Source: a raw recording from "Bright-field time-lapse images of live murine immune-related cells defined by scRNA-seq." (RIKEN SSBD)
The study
The depositors filmed single live mouse cells, isolated each with an automated cell picker and assigned its type by single-cell RNA sequencing. One set covers three cell lines (T cell, leukemia, hematopoietic progenitor), imaged as a mixture (inferred from the file name); another covers primary blood CD4+ T, CD8+ T and B cells.

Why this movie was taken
It is one of many recordings pairing a cell's appearance over time with its sequenced type; it was not chosen for an event. This cell was assigned to the leukemia line. No treatment or control is recorded; medium, temperature and substrate are unknown. Greyscale transmitted light, Nikon Ti2-E inverted microscope, 20x objective, one focal plane; brightness is optical contrast that depends on focus, not a reporter. One panel, 30 frames, 1 min apart, 0 to 29 min. The field is a 32 x 32 µm crop, enlarged 4x to 400 x 400 pixels (0.08 µm per pixel as shown; original 0.32 µm), with fixed contrast and no frames dropped or averaged. The crop appears re-centred on the cell in each frame (inferred), so travel across the dish cannot be read. No structure is labelled.

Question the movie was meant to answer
What do the shape, outline and internal texture of this cell look like over 29 min, and do they change?

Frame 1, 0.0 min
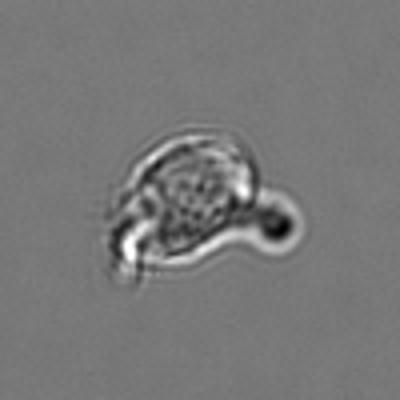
This leukemia-line cell is polarised and deformed rather than resting as a sphere, so its cortex is probably under uneven tension. White blood cells hold their shape with a thin actomyosin cortex under the plasma membrane. In other leukocytes, actin assembly pushes out a leading edge, myosin II contraction squeezes the rear into a uropod, and local detachment of membrane from cortex makes blebs, all within seconds to minutes. One frame per minute should therefore catch slower remodelling but miss individual bleb cycles.

Here the body spans roughly 11-12 µm and bulges on one side, while the opposite side is drawn into a smooth concave edge leading to a rounded knob about 3-4 µm across on a short neck. That knob could be a uropod, a bleb, or an attached particle or cell fragment; the continuous outline along the neck favours a part of the cell. At the other end, a strongly refracting, folded projection may be a ruffle or a retracting tail. The granular interior probably reflects nucleus and organelles, with no clear nuclear border, and the intact, well-defined outline gives no sign of lysis.

The recording asks whether this shape and texture persist; direction of movement cannot yet be assigned.

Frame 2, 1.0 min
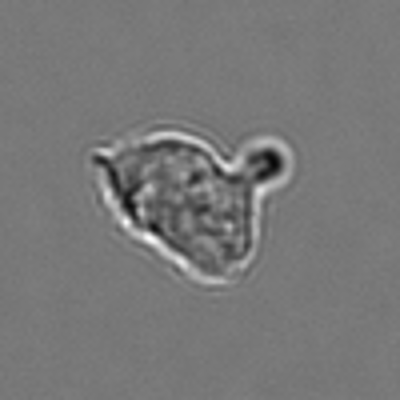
The leukemia-line cell moves about 5 µm in one minute and reshapes its whole body, so its cortex is probably being actively rebuilt rather than holding a fixed deformation. Measured against faint fixed marks in the background, it travels away from the knob, which makes the knob the trailing end. The domed body becomes a broad, angular one about 14 µm long: the bulge has shifted to the opposite flank, the former bulging side now dips toward the knob, and the strongly refracting fold has given way to a pointed corner with a long, fairly straight edge on the leading side. Actin-driven protrusion along that edge, with myosin-driven retraction behind, could do this. The cell may also have rolled or flipped, which could swap the flanks without much remodelling. The more even rim and interior suggest a flatter cell, though a focus shift could contribute.

The rounded knob persists at similar size on its short neck, now angled differently to the body. Persistence and a trailing position favour a uropod-like tail over a short-lived bleb, although a dragged fragment would trail too.

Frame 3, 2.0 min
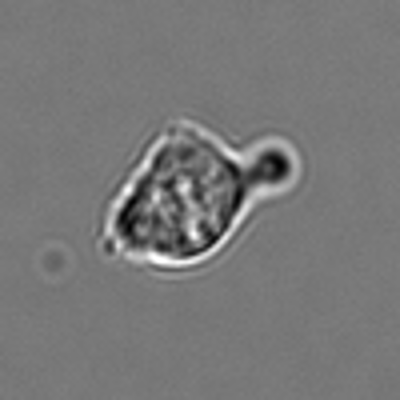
The leukemia-line cell has drawn itself into a clearer front-rear shape while travelling a further 9 µm or so away from the knob, probably by contracting its cortex toward the tail as its opposite edge advances. The angular body is more compact, its long pointed corner is gone, and both flanks now taper into the neck, which is longer and more nearly in line with the body. The leading edge, facing away from the knob, is still broad and fairly straight but shorter than a minute ago, with a small projection or adhering particle at one corner.

In migrating leukocytes, this shape comes from actin assembly at a broad front and myosin II squeezing a narrow uropod. The knob's third consecutive appearance, its smooth join to the body and its place behind the moving cell strengthen the uropod reading, and a free-floating particle becomes unlikely. An attached cell fragment remains possible, as does rolling of the cell.

The coarser, higher-contrast interior fits a body that has thickened as it compacted, though a focus change could do the same.

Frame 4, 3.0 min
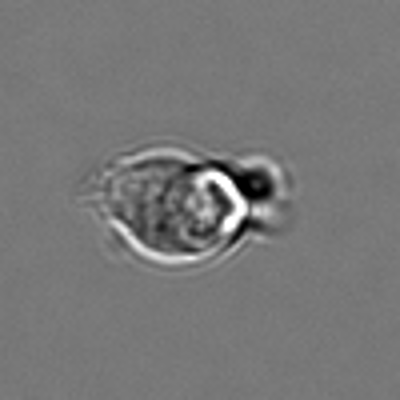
The leukemia-line cell narrows its broad, straight front into a taper while continuing to advance, and becomes an ellipsoid of about 11 by 9 µm. It travels roughly 6 µm away from the knob in this minute, and the end opposite the knob moves forward about 5 µm, so the broad edge was reshaped rather than withdrawn and a wide lamella is not required for travel. The narrow leading end carries a few faint, fine processes. These are probably filopodia or thin ruffle edges, since retraction fibres form where an edge pulls back and this end is advancing.

At the rear the knob sits almost against the body, its neck shortened. A thick, strongly refracting angular band now faces it, and a second, blurred projection lies alongside. Myosin II contraction could be drawing in the neck and heaping up membrane and cortex there as the knob catches up, but tilting or rolling of the cell would also foreshorten the neck and create a steep refracting edge. The knob's persistence and trailing place still favour a uropod over a single short-lived bleb.

A rounded granular area near the knob end may be the nucleus, though no border confirms it. The outline shows no sign of lysis.

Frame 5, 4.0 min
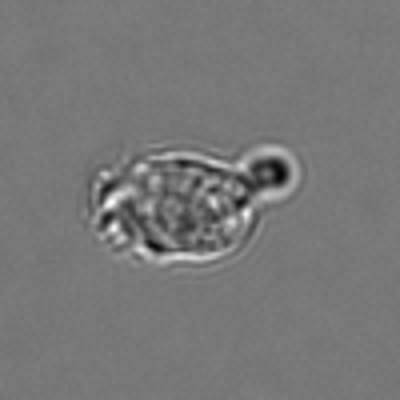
The leukemia-line cell slows and crumples its surface at the leading end, where several short, strongly refracting folds replace the fine processes of a minute ago. These are probably membrane ruffles, made when actin pushes out sheets that fail to stick and fold back. The cell still moves about 3 µm away from the knob, and the folded end itself advances by a similar amount, so it is an active front rather than a collapsing one. The fine processes were therefore more likely early protrusions than retraction fibres.

At the knob end, the angular band and the blurred second projection have both gone, so the band was a transient fold or a tilted surface rather than a lasting build-up of cortex. The knob, which moves only about 1 µm, stands clear again on its short neck, smooth and nearly spherical, as a lagging uropod would. The body stays near 10-11 by 8-9 µm, so remodelling is concentrated at its two ends. Its finer granularity may be organelles coming into focus.

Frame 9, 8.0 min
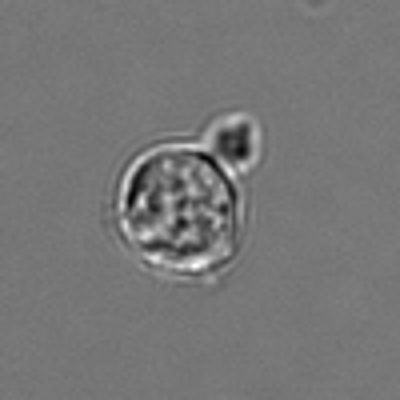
The leukemia-line cell pushes out a thin front, loses it and ends nearly round, yet keeps travelling with the knob behind it, so its polarity outlasts its shape. By 5 min the folded end has spread into a thin, finely granular lobe several micrometres long, which supports the earlier reading of those folds as ruffles at an actin-driven front. The body moves about 4 µm while the knob moves only 1-2 µm, so the neck is drawn out as the tail lags. By 6 min the lobe is gone but the neck is still long; by 7 min ridges cross the body, its leading end comes to a point, and the neck has shortened. The cell covers 9-10 µm between 6 and 7 min, with no broad front visible at either time, and the knob keeps pace.

By 8 min the body is a disc about 10 µm across, after another 5 µm of travel away from the knob. Actomyosin tension has probably rounded the body without erasing the front-rear axis, although rolling to an end-on view could contribute. The ridges may have been surplus membrane folding as the cell contracted. The knob turns from round to elongated to angular, which argues against a rigid bead and fits a soft, uropod-like tail.

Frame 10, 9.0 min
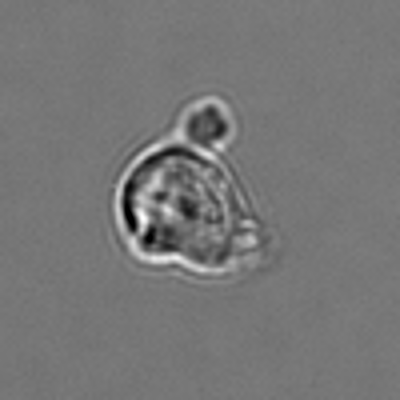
The leukemia-line cell puts out a thin side protrusion while still travelling away from its knob, so the near-round shape at 8 min did not mean that it had stopped. A sheet about 2-3 µm deep now lies outside the curved edge of the granular body. Its margin runs straight from near the knob to a blurred, folded tip. The sheet is probably an actin-driven lamella or ruffle lifting out of the focal plane. A bleb is less likely, because pressure usually makes a smooth dome.

The body moves about 4-5 µm, at a steep angle to the sheet rather than toward it, so the sheet is a side branch and not yet the leading front. The opposite flank stays smoothly rounded, while a shallow notch indents the body between it and the sheet, perhaps from local cortical contraction or simply the edge of the new bulge.

The knob is rounded again and still joined to the body. It lies roughly at right angles to the sheet but still on the trailing side of the moving cell, so this arrangement does not count against a uropod.

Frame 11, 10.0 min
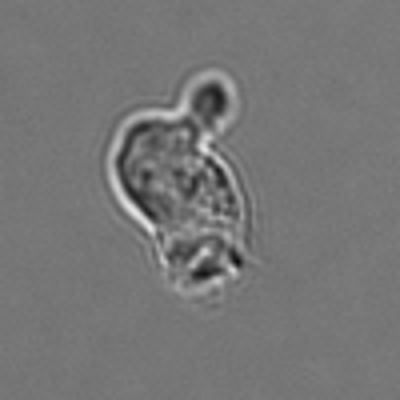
The leukemia-line cell replaces its side sheet with a new front on the end opposite the knob, bringing protrusion back in line with its travel. The near-round body becomes a tapering one about 14 by 10 µm without the knob. The straight-edged sheet no longer stands off the flank, which pulls in by 2-3 µm, while a ruffled, strongly refracting zone about 4 µm deep now caps the far end and advances about 6 µm. The knob keeps almost the same direction, so a turn of the whole cell in the plane cannot have carried the sheet there; rolling about the long axis could contribute. Actin assembly has probably shifted along the edge, with sheets folding back as they fail to stick. The thick rim on the other flank stops abruptly where this zone begins, as expected where the rounded body gives way to a thinner, folded lamella.

The whole body moves about 3-4 µm directly away from the knob, so the front outruns the body and stretches it. One side of the neck flows smoothly into the body while the other is sharply cleft, perhaps by local contraction.

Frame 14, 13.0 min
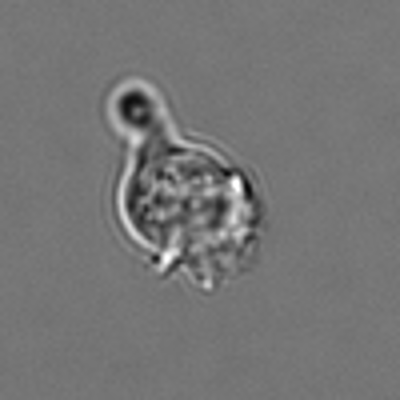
The leukemia-line cell keeps one front-rear axis for several minutes while its front repeatedly collapses and reforms, and it travels about 17 µm with the knob behind, so polarity now clearly outlasts any single protrusion. By 11 min the ruffled cap has shrunk to a fringe of fine processes with a small side projection. By 12 min a new lobe about 4 µm deep extends beyond a sharp transverse ridge, probably where the thick granular body meets a thinner lamella. By 13 min the front is a broad, ragged, granular zone, with a strongly refracting fold at each end where the smooth rim stops. Actin probably keeps assembling here, but the sheets fold back or retract.

From 11 to 13 min the knob and front swing together by roughly 60°, staying opposite each other, while the line of travel changes by only about 10°. The body therefore swings across its path rather than steering, and the knob sweeps about 12 µm in the last minute against 8 µm for the body. The sharp cleft beside the neck has gone, and the body now tapers smoothly into it, which strengthens the uropod reading.

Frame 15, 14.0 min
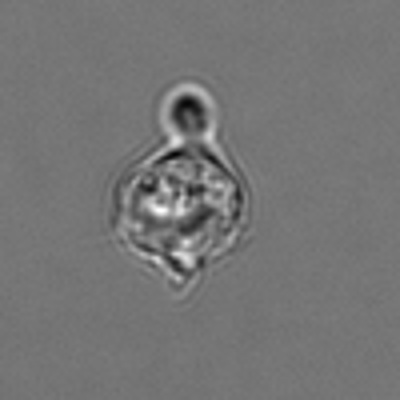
The leukemia-line cell narrows its broad front to a single point while keeping its front-rear axis, so the front has collapsed again without loss of polarity. The ragged granular zone and the strongly refracting folds at its two ends are gone; a small triangular projection about 2-3 µm long remains opposite the knob. Actin-driven sheets have probably retracted or folded in, leaving either a remnant or a new narrow protrusion. Travel slows to about 3 µm in this minute, as expected when little front is left to drive it, and still runs broadly away from the knob.

A curved ridge now crosses the middle of the body, the same pairing of ridge and pointed end seen at 7 min, before the cell rounded. It may be surplus membrane buckling as the cortex contracts, but the edge of the nucleus or a shift in focus could look similar.

The knob and front swing back together by about 30°, reversing the turn of the previous minutes while the path stays nearly straight, so the body wobbles about its line of travel. The neck is shorter, with both shoulders sloping evenly into it, which fits a tail continuous with the body.

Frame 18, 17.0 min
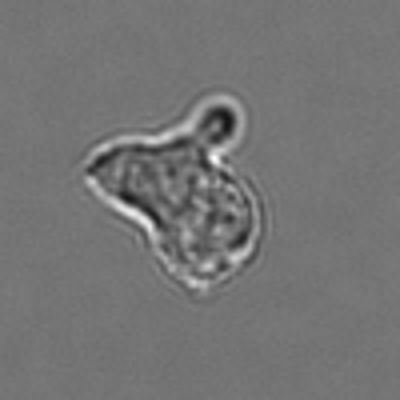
The leukemia-line cell keeps its front-rear axis until 16 min, then grows a second pole on its flank while still advancing on the ragged side. By 15 min the point has widened into a ragged fringe opposite the knob, so the front had re-formed. By 16 min a deep, strongly refracting fold runs inward from that front, dividing a ragged, granular lobe from a smooth, rounded one. By 17 min a smooth wedge about 5-6 µm long projects roughly at right angles to the knob, and a small ragged tip remains near the old front.

The cell travels about 20 µm over these three minutes on a fairly constant heading. In the last minute the ragged end advances about 7 µm and the wedge's tip only about 3 µm, so the ragged end is still the leading front and the wedge is a side branch. The fold probably became the concave edge between them. The wedge's smooth, thick rim suggests a taut cortex rather than a loose ruffle, although rolling could also expose it. The knob swings about 55° by 16 min, then partly back, still on the trailing side. Its neck is smooth toward the wedge but cleft opposite, as at 10 min.

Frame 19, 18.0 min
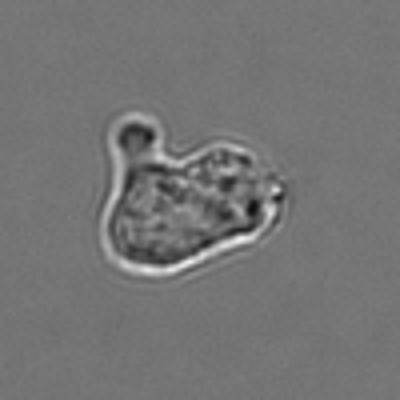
The leukemia-line cell steers sharply toward its ragged front and absorbs the side pole within a minute, so the smooth wedge was a brief side branch. The line of travel bends by about 80° as the cell moves 6 µm, and going round the outline from the knob, the order of smooth flank, wedge, ragged tip and granular lobe is preserved if the whole cell turned by about 60°. On that reading, the wedge has become a blunt bulge, its concave edge has straightened, and the small tip has widened into an irregular end with a strongly refracting speck and a broken rim. Because path and body turn together, this is steering rather than a spin in place. Cortical tension probably pulled the wedge in while actin assembly continued at the ragged end, although rolling could also shorten the wedge. In other leukocytes, polarised cells often make a U-turn by steering the existing front instead of building a new one (PMC8595366).

The knob's neck is now broader and the sharp cleft has opened into a shallow notch. That continuity favours a uropod over an attached fragment, yet the front lies well off the opposite side, so the front-rear axis remains bent.

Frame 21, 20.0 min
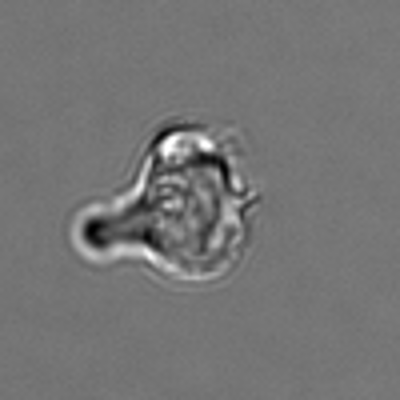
The leukemia-line cell goes on steering in the same sense as it travels about 12 µm, then rearranges its active edge while its tail lengthens. By 19 min the knob and the ragged end have swung together by about 55-60°, and the path has bent by a further 40°, so the bent axis survives the turn. The body has stretched to about 14 µm, and the ragged end has narrowed to a point bearing a thin spike 2-3 µm long, probably a bundled actin protrusion or a folded sheet seen edge-on.

By 20 min the spike is gone and the body is compact. The smooth flank facing away from the knob has become a thin, broken rim with a small forked process and advances about 4 µm, so active membrane has spread back toward the side opposite the knob. Nearby, a strongly refracting dome has appeared behind a sharp ridge. It could be a bleb or a thick fold tilted out of focus.

The neck has lengthened to about 4 µm and flares smoothly into the body on both sides, as a uropod drawn out behind an advancing body would. That strengthens the uropod reading, though rolling could expose more neck.

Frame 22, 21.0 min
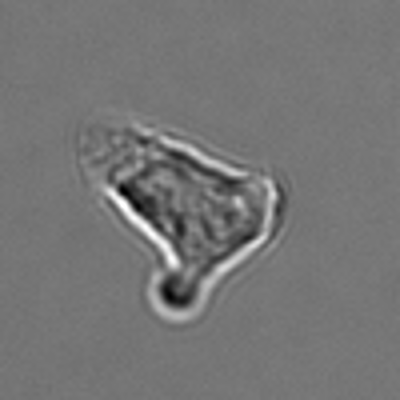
The leukemia-line cell concentrates its protrusion into one thin lobe beside its line of travel, so it stays polarised and keeps turning in the same sense along a bent axis. It moves about 10 µm in this minute, its path bending by another 50-60°. If the whole cell turned by about 65°, as the knob's swing suggests, the strongly refracting dome of 20 min lies where a faint, granular lobe about 4 µm deep now spreads. The dome was therefore probably a thick or lifted fold that flattened into an actin-rich lamella, which makes a bleb less likely.

The broken, forked edge opposite the knob has become a smooth, nearly straight rim, so the activity spreading there at 20 min did not last. Smooth rims now flank the body and stop abruptly where the thin lobe begins, as if cortical tension restrains the sides while the front stays soft. A front set off to one side of the tail axis would pull the cell round, which may be why it turns.

The neck has almost vanished, smooth on one side and sharply notched on the lobe side. Contraction could draw it in, though rolling would foreshorten it too; the knob still trails the moving body.

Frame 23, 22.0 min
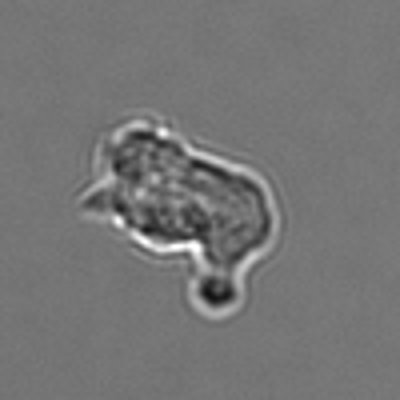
The leukemia-line cell pushes its body forward into the thin lobe, so that end remains its active side. A blunt, thicker head, packed with coarse granules, replaces most of the faint sheet, of which only a narrow margin remains, and a spike about 2-2.5 µm long projects beside it. The cell travels about 5 µm toward this end and the head reaches about 4 µm beyond the lobe's former margin, which favours cytoplasm and organelles flowing forward over a sheet that contracted back; a focus change could exaggerate the granularity. The spike is probably a folded remnant of the sheet or a new narrow actin protrusion. The broken, beaded rim remains confined to this end, supporting a softer front beside smoother, tenser flanks.

The angular corner opposite the knob has rounded off, while the formerly straight flank bulges and meets the neck at a sharp corner. The knob turns by about 25° and the front hardly at all, so in-plane turning alone cannot explain this reshaping. The neck re-emerges, about 2 µm long and continuous with the smoother-textured rear, as the knob moves less than the body, which favours a lagging uropod.

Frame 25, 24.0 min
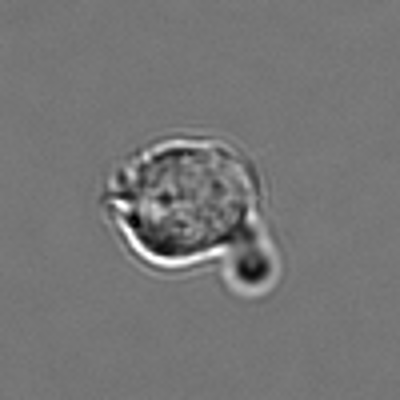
The leukemia-line cell surges forward by about 12 µm, the largest step so far, then rounds up behind a small active front while still moving about 5 µm. By 23 min the blunt head has merged into an oval body and the spike has given way to short ridges. By 24 min the body is nearly round, about 9.5-10 µm across, with a ruffled point 2-3 µm long on its leading side. As at 8 min, rounding does not cost the cell its polarity. The rear has probably been pulled up to the front by actomyosin contraction, while actin still assembles, or surplus membrane stays folded, at the tip. The head seen at 22 min was thus overtaken by the body, not withdrawn.

By 23 min the granular mass stands apart from a paler tail root, which narrows into a short neck by 24 min, as if contents moved forward out of the rear. Front and knob swing roughly the same way by 25-35° as the path bends in the same sense, so the whole cell is still steering. The knob stays attached and trails but blurs, suggesting tilt or a focus change.

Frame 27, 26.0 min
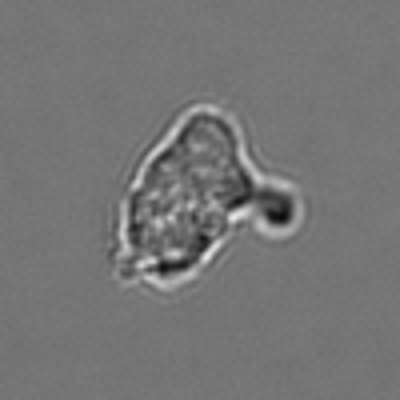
The leukemia-line cell rounds up almost completely while moving another 5 µm, then nearly stops and stretches into a two-ended body, so its polarity is briefly contested. By 25 min the ragged point is gone and a curved, ruffled band about 2 µm deep covers a neighbouring, still forward-facing part of the body. The active edge and knob shift in opposite directions, so in-plane turning alone cannot explain this, though rolling could.

By 26 min the body is roughly 14-15 by 9 µm, with a smooth, blunt lobe where part of the ruffled band had been and a ragged tip with a strongly refracting fold at the other end. Against the fixed background, the ragged end has pushed out by nearly 5 µm, while the smooth lobe's tip stays where the round cell's edge already lay. The lobe therefore stands out mainly because a neighbouring flank has drawn in by about 2 µm, and it need not be a pressure-driven bulge. Actin assembly at the ragged tip has probably stretched the cell sideways, away from its recent path.

The neck is smooth toward the lobe and cleft opposite, as at 17 min. It lengthens at 25 min, then shortens, and the knob hardly moves.

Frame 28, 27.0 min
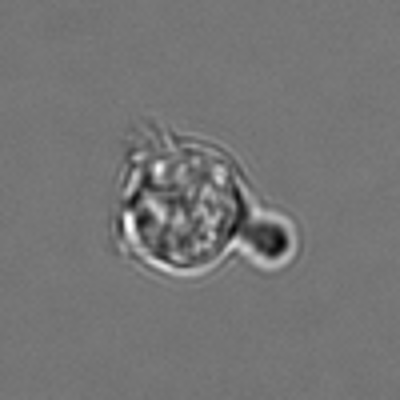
The leukemia-line cell withdraws its ragged end within a minute and contracts to a nearly round body about 10 µm across, still almost stationary, so that side extension was not a lasting front. The ragged end pulls back by nearly 5 µm to about where the outline lay at 25 min, while the smooth lobe's edge hardly moves and simply merges into the round contour. Cortical tension probably drew the extension in, although rolling to a more end-on view could also shorten it.

Rounding again leaves a local asymmetry. Fine, faint processes 2-3 µm long fan out between the two former ends, where the rim is broken. They could be new thin actin protrusions, or retraction fibres from the edge that drew in by 26 min. A ridge and coarse granules just inside may be folded surplus membrane, though a tilted surface could look similar.

The knob swings only about 10-15°, so in-plane turning explains little. Its cleft has opened and both sides now flare smoothly into the body, modestly favouring a uropod over an attached fragment.

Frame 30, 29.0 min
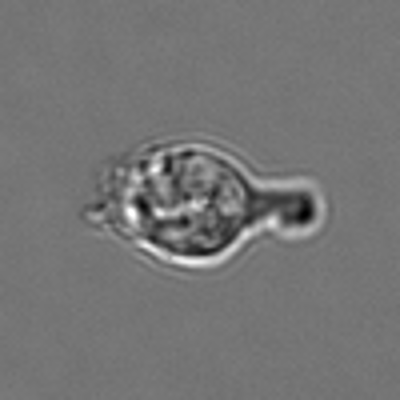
The leukemia-line cell ends its pause, rebuilds a front opposite the knob and sets off again. At 28 min it is still almost stationary, moving about 1 µm; a low, smooth dome stands on the flank between the fine processes and the knob, set off by a folded notch from a granular, ragged end. The dome rises only about 1 µm beyond the earlier outline, so indentation at the notch accounts for part of it; slight pressure-driven bulging is also plausible. By 29 min the dome is gone, the body is oval, and a thin, ragged lobe about 3 µm deep with a small refracting tip lies opposite the knob. The front advances about 8 µm and the body about 6 µm, so actin-driven protrusion has probably prevailed there.

The knob moves less than the body, and the neck lengthens to roughly 3-4 µm, flaring smoothly into the body despite a notch near the knob. A uropod drawn out behind a restarting cell would do this. Over 29 min the cell keeps its knob, granular interior and intact outline while its fronts repeatedly form and collapse, and it travels a path of roughly 165 µm to end about 75 µm from its start, mostly with the knob behind.

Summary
The leukemia-line cell appears to be a migrating cell whose long-lived tail-like knob trails behind it and outlasts every front it makes. Faint fixed marks in the background reveal its travel: about 165 µm of path in 29 min, typically 5-6 µm per minute, ending about 75 µm from the start. In leukocytes generally, Rac-driven actin assembly pushes out the front while RhoA/ROCK and myosin II contract the rear near the uropod (PMC7073024). That balance probably explains this cell, but no protein is labelled.

From 0 to 17 min the cell holds a broadly constant course away from the knob, although its fronts keep changing: folds at 4 min, a thin lobe at 5 min, a nearly round body at 8 min, a side sheet at 9 min, a ruffled front at 10 min and a point at 14 min. A smooth side wedge at 17 min is absorbed by 18 min. Between about 17 and 24 min the cell steers through a loop of roughly 280°, keeping its front off the tail axis. A thin lobe at 21 min fills with granular cytoplasm at 22 min, and the cell then advances about 12 µm in one minute. It stalls at about 25-28 min, extending and withdrawing a ragged end at 26-27 min, and restarts at 29 min with a ragged front opposite a long neck.

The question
The movie answers the question clearly for outline and only partly for texture and the cause of change. The body shifts repeatedly between nearly round and about 10 µm across (8, 27 min), pointed (14 min), elongated and bent (22 min), and oval with opposed front and tail (29 min). Rounding does not always mean stopping, since the cell was moving at 8 and 24 min. The margin alternates between smooth stretches and ragged, folded ones. The knob persists, although its shape and neck length vary. The interior stays granular, but its coarseness changes with both body shape and focus, and no nuclear border can be confirmed. The outline shows no sign of lysis. Rolling may mimic some remodelling. Two of three other leukemia-line cells examined carry the same stalked knob and also travel away from it, while the third lacks it at first, so the knob is common in the line but not universal.

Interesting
1. The knob stays attached and the cell moves within 60° of directly away from it in 25 of 29 intervals. It is probably a uropod; its recurrence behind sibling cells makes a chance fragment unlikely. Confidence is moderate to high that it is part of the cell, but low that it sets the axis. Membrane dye, a uropod marker such as CD44 or phosphorylated ERM, and photobleaching across the neck would confirm it.

2. Not every smooth pole is a protrusion. The wedge at 17 min advanced only about 3 µm while the ragged end advanced about 7 µm, and the lobe at 26 min stayed in place while the opposite end extended. Ragged ends seem to do most of the advancing. Confidence is moderate for the movements and low for the mechanism. Imaging F-actin and membrane in 3D every few seconds, with Arp2/3 or myosin II inhibition, would test this.

3. The cell reorients in two ways. At 11-14 min it swings about 60° and back about 30° without changing course much; at 17-24 min body and path turn together, so it steers. Polarised neutrophils also often make U-turns with their existing front (PMC8595366). An off-axis front may cause the loop, with moderate confidence for steering and low confidence for the cause. Uncropped tracking with adhesion imaging on defined substrates would test it.

